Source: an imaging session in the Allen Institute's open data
# A few degrees of eye position decide which cells report a familiar picture

Two neurons in the primary visual cortex of this mouse preferred the same photograph, and they took turns responding to it. With the eye turned slightly one way, the first answered 90% of presentations and the second 1%. With the eye a few degrees the other way, the first answered 5% and the second 59%. Averaged over the hour, both looked unreliable. Each was probably reporting quite faithfully what fell on its own part of the retina.

This was common in the patch of cortex described here, and it mattered because so few cells were active. Five of 123 neurons produced almost two thirds of the measured activity, and the two most active fired when a picture disappeared. Long familiarity with the pictures had not given this circuit a fixed set of cells for each one.

## The circuit and the experiment

Excitatory neurons in layer 2/3 of primary visual cortex (V1) combine input from layer 4, from their neighbours and from other cortical areas, and pass the result to higher visual areas. Each responds to a pattern within a limited region of the retina, its receptive field. Strong local inhibition keeps most of them quiet most of the time.

The 123 cells lay in one plane, 175 micrometres deep, in a four-month-old female mouse from the Allen Institute's Visual Behavior project. They carried the calcium indicator GCaMP6f and were imaged 31 times a second. "Activity" below means the summed size of calcium events. This measure favours bursts and misses many single spikes, so a silent cell is one with no detectable event.

The head-fixed mouse could run on a disc. For an hour, one of eight natural pictures, here called A to H, was flashed for a quarter of a second, followed by half a second of grey. The picture repeated several times and then changed, and a lick after a change earned water. Of the scheduled flashes, 194 were omitted. Five minutes of grey came before and after the task, and a 30-second film was shown ten times at the end.

The mouse had met these pictures in 14 earlier sessions, but on this day it hardly played. After five free rewards, it licked in time for only 14 of 334 changes. It ran for 90% of the hour, at a median 31 cm/s, covering about a kilometre. This is therefore the cortex of a trained, alert animal that was mostly not collecting rewards. All measurements come from this one session; other work and guesses are marked as such.

## A handful of cells dominate, led by two offset cells

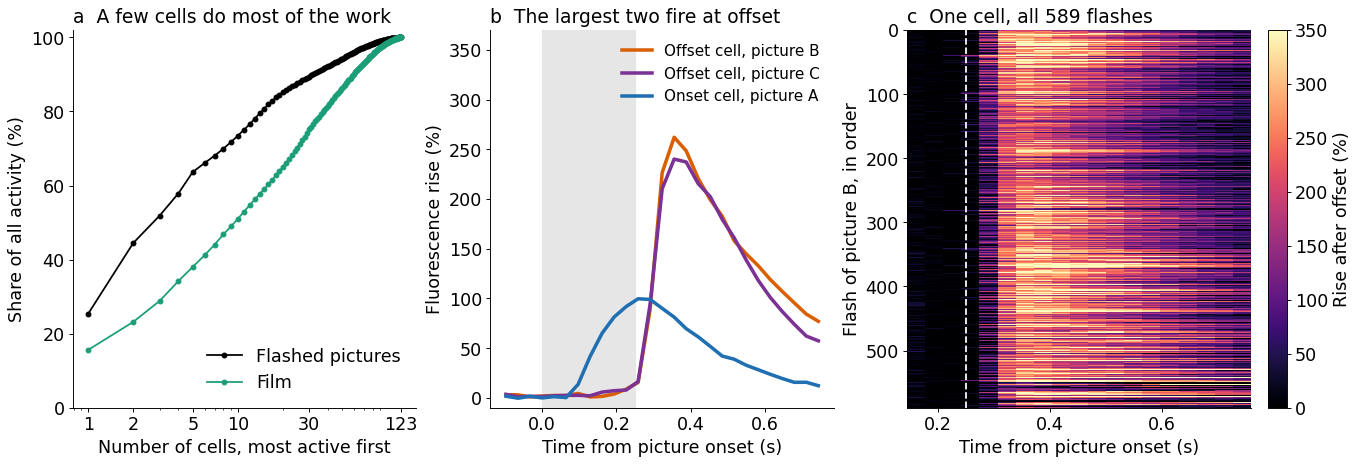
*Activity was concentrated in very few cells (a). The two largest responders rose after the picture, shaded grey, had gone (b, first flash after a change). One did so throughout the hour (c; the dashed line marks picture offset).*

An average flash and the gap after it contained events from 2.3 cells, against 1.1 to 1.4 for an equal stretch of grey screen. Sixty-six cells distinguished among the pictures better than chance, but most did so through rare events. Only 18, called the dependable cells here, answered more than a tenth of the flashes of their best picture, and only five answered more than half. The typical dependable cell gave its second-best picture about a tenth of its best response.

These few were enough to read the picture. Events in the 18 identified it on 73% of held-out flashes, where chance is 12.5%. All 123 together reached 74%, and the other 105 alone 25%. This agrees with earlier work in mouse V1, in which a small number of highly responsive cells sufficed to decode a natural image (Yoshida and Ohki, 2020). The quiet cells did carry weaker signals. Their fluorescence identified about half of the flashes, but added little to the 84% reached with the dependable cells' fluorescence.

The surprise is when the leading cells fired. Two neurons produced about 45% of all activity during the task, and both were nearly silent while their picture was on the screen. One answered 587 of 589 flashes of picture B, and the other 511 of 553 flashes of picture C. Each burst about 65 ms after the picture vanished, raising its fluorescence by roughly 250%. In both, nine tenths of the bursts fell within a window about 40 ms wide. Such precision points to the offset as the trigger, though flash duration never varied to prove it.

These bursts were visual responses and not predictions from the rhythm. When an expected flash of the preferred picture was omitted, neither cell gave its burst, on any of 31 and 18 occasions. More than a quarter of the selective cells also peaked shortly after offset, though far more weakly.

The likely mechanism is ordinary. For the retina, returning to grey is a contrast step opposite to the one at onset. A cell whose receptive field matches the photographic negative of the picture would be inhibited during the flash and driven when it ends, perhaps helped by rebound. Why these two responded so strongly is unknown. The indicator exaggerates bursts: counting responses regardless of size, the leading pair's share falls to 18%. The picture B cell was also unusually bright and lacked a clear dark nucleus, so its amplitude deserves more caution than its timing.

## Eye position switches cells on and off

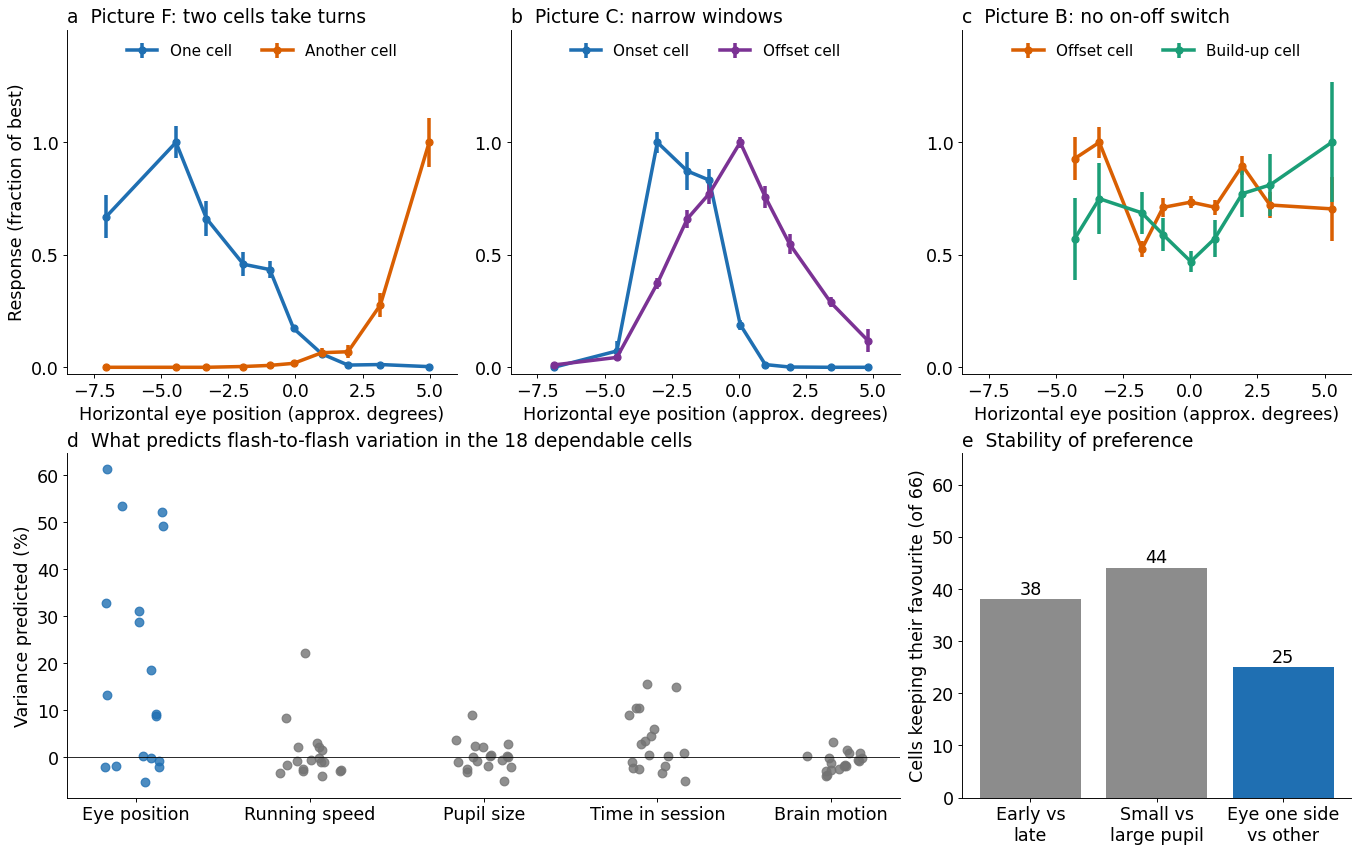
*Responses to an unchanging picture at different eye positions (a–c). Eye position predicted held-out responses better than other variables did (d), and disturbed picture preference most (e, comparing the outer thirds of each variable).*

The eye held a position for seconds and then jumped, mostly horizontally. It made 496 such saccades during the task, with a median size near 4 degrees, and stayed within about 4 degrees of centre on 90% of flashes. These angles rest on an assumed eye size and could be about half as large again.

Small as they were, the shifts significantly affected 30 of the 66 selective cells, including 11 of the 18 dependable ones. In those 11, eye position predicted a median 31% of the flash-to-flash variance in response to the best picture, with a range of 9 to 61%. Time in the session predicted a median 3%. Pupil size, sideways movement of the brain and running speed typically predicted about none, although running predicted 22% in the picture C offset cell.

The sharpest cell answered picture C on 96% of flashes when the eye lay within a window about 4 degrees wide. With the eye 1.5 degrees or more beyond one edge of that window, it answered 1%. Beyond the other edge it answered 7%. The offset cell for the same picture had its own window, centred 2 to 3 degrees away.

Cells switched from one flash to the next. Some saccades fell between two flashes of the same picture and should have altered a cell's response substantially. In 234 such cases where the response did change, it moved in the predicted direction 95% of the time. Slow drift cannot do that. The dependence also persisted during steady running away from saccades and licks, and after removing the glow of the surrounding axons and dendrites, the neuropil.

Eye position could even imitate a circuit interaction. The two cells of the opening paragraph were negatively correlated across flashes of picture F (−0.21), as if they inhibited each other. With eye position accounted for, the correlation was 0.04.

The probable cause is that the picture slides across the receptive field. Mouse V1 fields are commonly ten degrees or more across, but many contain narrower light and dark subregions. A small shift can move an edge out of register with them, and a high firing threshold, compounded by the indicator's bias towards bursts, would turn that modest loss of input into silence.

One picture appeared to be an exception. Among cells answering more than a fifth of their best picture's flashes, none of the three preferring B depended significantly on eye position, against all nine preferring other pictures. The population's response predicted 16 to 68% of the variance in eye position for each of the other seven pictures, but almost none for B or during omissions. This argues against a general eye-position signal that scales all responses. My guess is that B presents this part of cortex with a roughly horizontal contour, which a horizontal shift leaves unchanged. The pictures were not available to check.

## Preferences survive the hour better than they survive a glance

Between the first and last thirds of the task, 16 of the 18 dependable cells kept their favourite picture. The same number kept it between small and large pupil. Only nine kept it between the two outer thirds of eye position, which lay about 4 degrees apart. Several did not adopt a new picture so much as fall nearly silent.

Among all 66 selective cells, 38 kept their favourite across time, 44 across pupil size and 25 across eye position. Arbitrary splits of the same size gave about 45, so time had a small effect and gaze a much larger one.

A readout fitted at one eye position named the picture on 75% of new flashes at that position, but on 48% at the other. Moving a readout between early and late in the session cost much less, from 76% to 70%. Yet a single readout fitted across all eye positions scored 70% and 77% at the two sides. Gaze changed which cells carried the picture, but a downstream neuron that pooled them could still recognise it.

The median dependable cell kept 95% of its response from the first half of the task to the second. The neuropil's flash response roughly halved over 50 minutes, but its level between flashes rose while its peak stayed put, so this need not be habituation. Other work has shown that changes in behavioural state can masquerade as drift in a neural code (Sadeh and Clopath, 2022). In this session, gaze was the larger hazard.

## A change boosts the onset response, but one cell prefers repetition

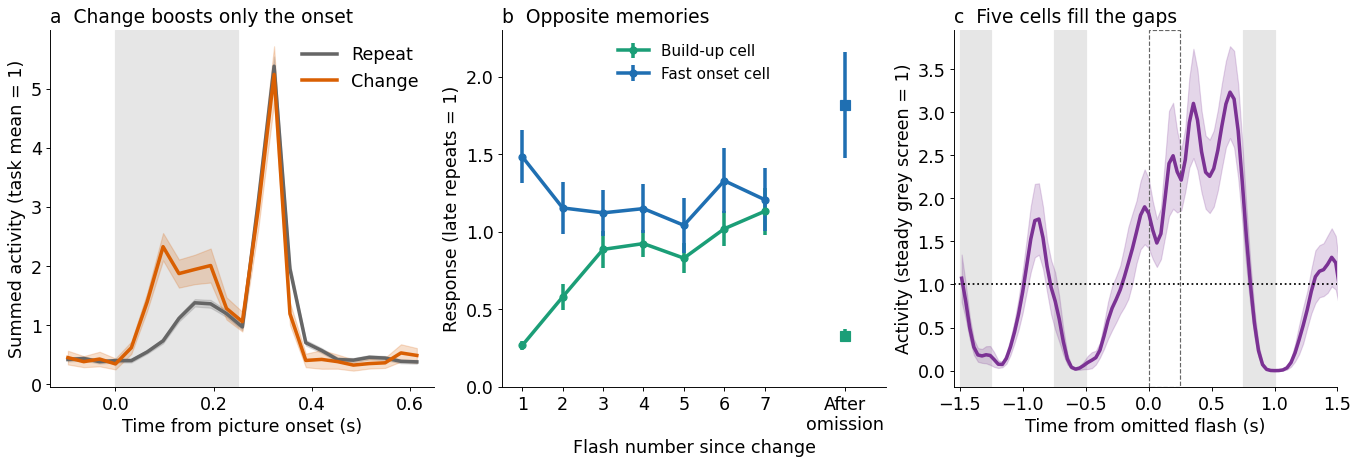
*A new picture strengthened the onset response but not the offset peak (a, calcium events). Two cells had opposite dependence on recent flashes (b). Five cells were suppressed by flashes and, as a group, climbed through an omission, outlined by dashes (c).*

In the first 160 ms of a changed picture, the population produced 2.1 times as much event activity as for later repeats of that picture. Events exaggerate the difference, probably because slightly weaker responses escape detection. Fluorescence, allowing for the fading signal of the previous flash, rose about 1.45 times as much (95% interval 1.2 to 1.8), and only 1.2 to 1.3 times in the strongest onset cells. The boost occurred without licking and came before any change in running. It was gone by the second flash.

The offset response received no boost. Because offset activity was so large, total activity over the whole cycle rose by just 11%. The extra activity was confined to a brief early window.

A single omitted flash raised the next onset response 1.6-fold in events and 1.3-fold in fluorescence, although the picture was the same. Much of the change signal is therefore probably recovery from adaptation, such as depression at recently used synapses, and needs no explicit comparison between pictures.

One cell did the reverse. Its fluorescence rose 10% on the first flash of picture B, 22% on the second and about 39% on later repeats. One omission reset it to 13%. The pattern held in both halves of the session. This neuron effectively signalled that B had been repeating without interruption, with a memory that bridged half a second of grey but was largely lost after a second and a quarter. Facilitating synapses or fading inhibition could produce this. So, in part, could residual calcium acting on a nonlinear indicator.

## Five cells fire in the gaps

The population as a whole did not announce omissions. An omitted cycle contained 1.3 active cells, much like steady grey. Five cells, however, were more active during omissions than during flashes, three of them clearly so.

Within about a tenth of a second, each flash pushed their combined activity down to 7% of its grey-screen level. They recovered late in the ordinary gap, and if no picture came they kept climbing, averaging 2.7 times the grey-screen level until the next flash shut them off. One of the five merely regained its grey-screen level. Individually they fired on only 9 to 28% of omissions.

Their rise began before the missing flash was due, which makes release from inhibition, with an overshoot, more likely than an error signal. One of them fired mainly after pictures C and F, and after C even on its first flash, so its gap activity carried a trace of what had just been seen. Electrical recordings in this task likewise show visual cortical firing ramping straight through omissions (Nitzan and Buzsáki, 2025). Such ramps are typical of VIP inhibitory neurons with familiar pictures and rare among excitatory cells (Garrett and colleagues, 2020). These five may be released by that VIP activity, but no interneurons were recorded.

## A film recruits a different cast

The quiet majority was capable of responding. During the film the median cell was five times as active as during the task, although the mouse ran less, and total activity about doubled. Fifty-seven cells responded at repeatable moments, including 28 of the 57 that had shown no picture preference. In all, 94 of the 123 cells had a demonstrable visual response to one stimulus or the other.

A cell's rank in the task said nothing about its rank in the film (correlation 0.06). The picture B offset cell, the most active neuron of the preceding hour, produced no detectable event in five minutes of film. Ten cells were needed to account for half of the film activity, against two to five in any five minutes of the task.

Dominance thus seems to come from the match between a cell and a stimulus. The film offers motion and many more patterns, so more receptive fields may find a match. Familiar pictures are also known to drive these cells less than novel ones (Garrett and colleagues, 2020). This session cannot separate those explanations.

## The mouse braked for changes it did not report

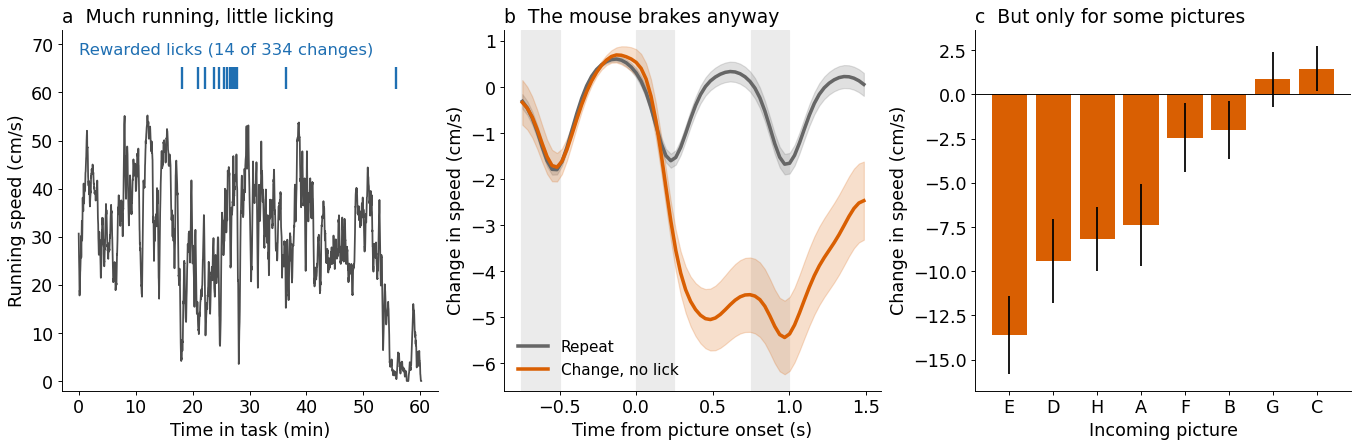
*Rewards were rare and clustered (a). Running slowed after changes that drew no lick (b), by an amount that depended on the incoming picture (c).*

Twelve of the 14 rewarded licks came within one ten-minute spell. Yet the other changes did not all go unnoticed. Across 264 changes with no nearby lick, the running mouse slowed by 4.8 ± 0.7 cm/s from about 36 cm/s, beginning roughly 0.2 seconds after onset. Repeats produced only a small rhythmic dip, while omissions slowed it by about 2 cm/s. In the first 18 minutes, before it had earned any reward, changes slowed it by 7.4 cm/s. These are averages: a drop of more than 10 cm/s followed 25% of changes and 11% of repeats.

Braking depended on the picture. It reached 13.6 cm/s for E and was absent for C and G, and this pattern repeated across the two halves of the session (correlation 0.88). It may be an orienting response, or the first step of a trained stop-and-lick sequence that was never completed.

This patch of V1 did not predict it. The size of the local onset response was unrelated to braking on single changes, and the pictures that drove the two giant offset cells caused little or none. Braking presumably drew on other parts of the visual field or other pathways.

Low arousal is an unlikely reason for the missed rewards. The pupil widened by 10% over the first 50 minutes, although unreported changes caused no average dilation. While the mouse ran, pupil size was barely related to the number of active cells (correlation 0.05). State mattered clearly only in the last ten minutes, when the mouse began to stop. During those pauses the pupil was 14% narrower, and 1.5 cells were active per flash against 2.6 during running, in line with the known enhancement of V1 responses by locomotion.

The simplest account of this circuit is a bank of high-threshold detectors fixed to the retina. Behavioural state and the last second of stimulation adjusted how strongly they responded. Which of them responded depended on the picture, on whether it was appearing or vanishing, and on exactly where the eye was pointing.

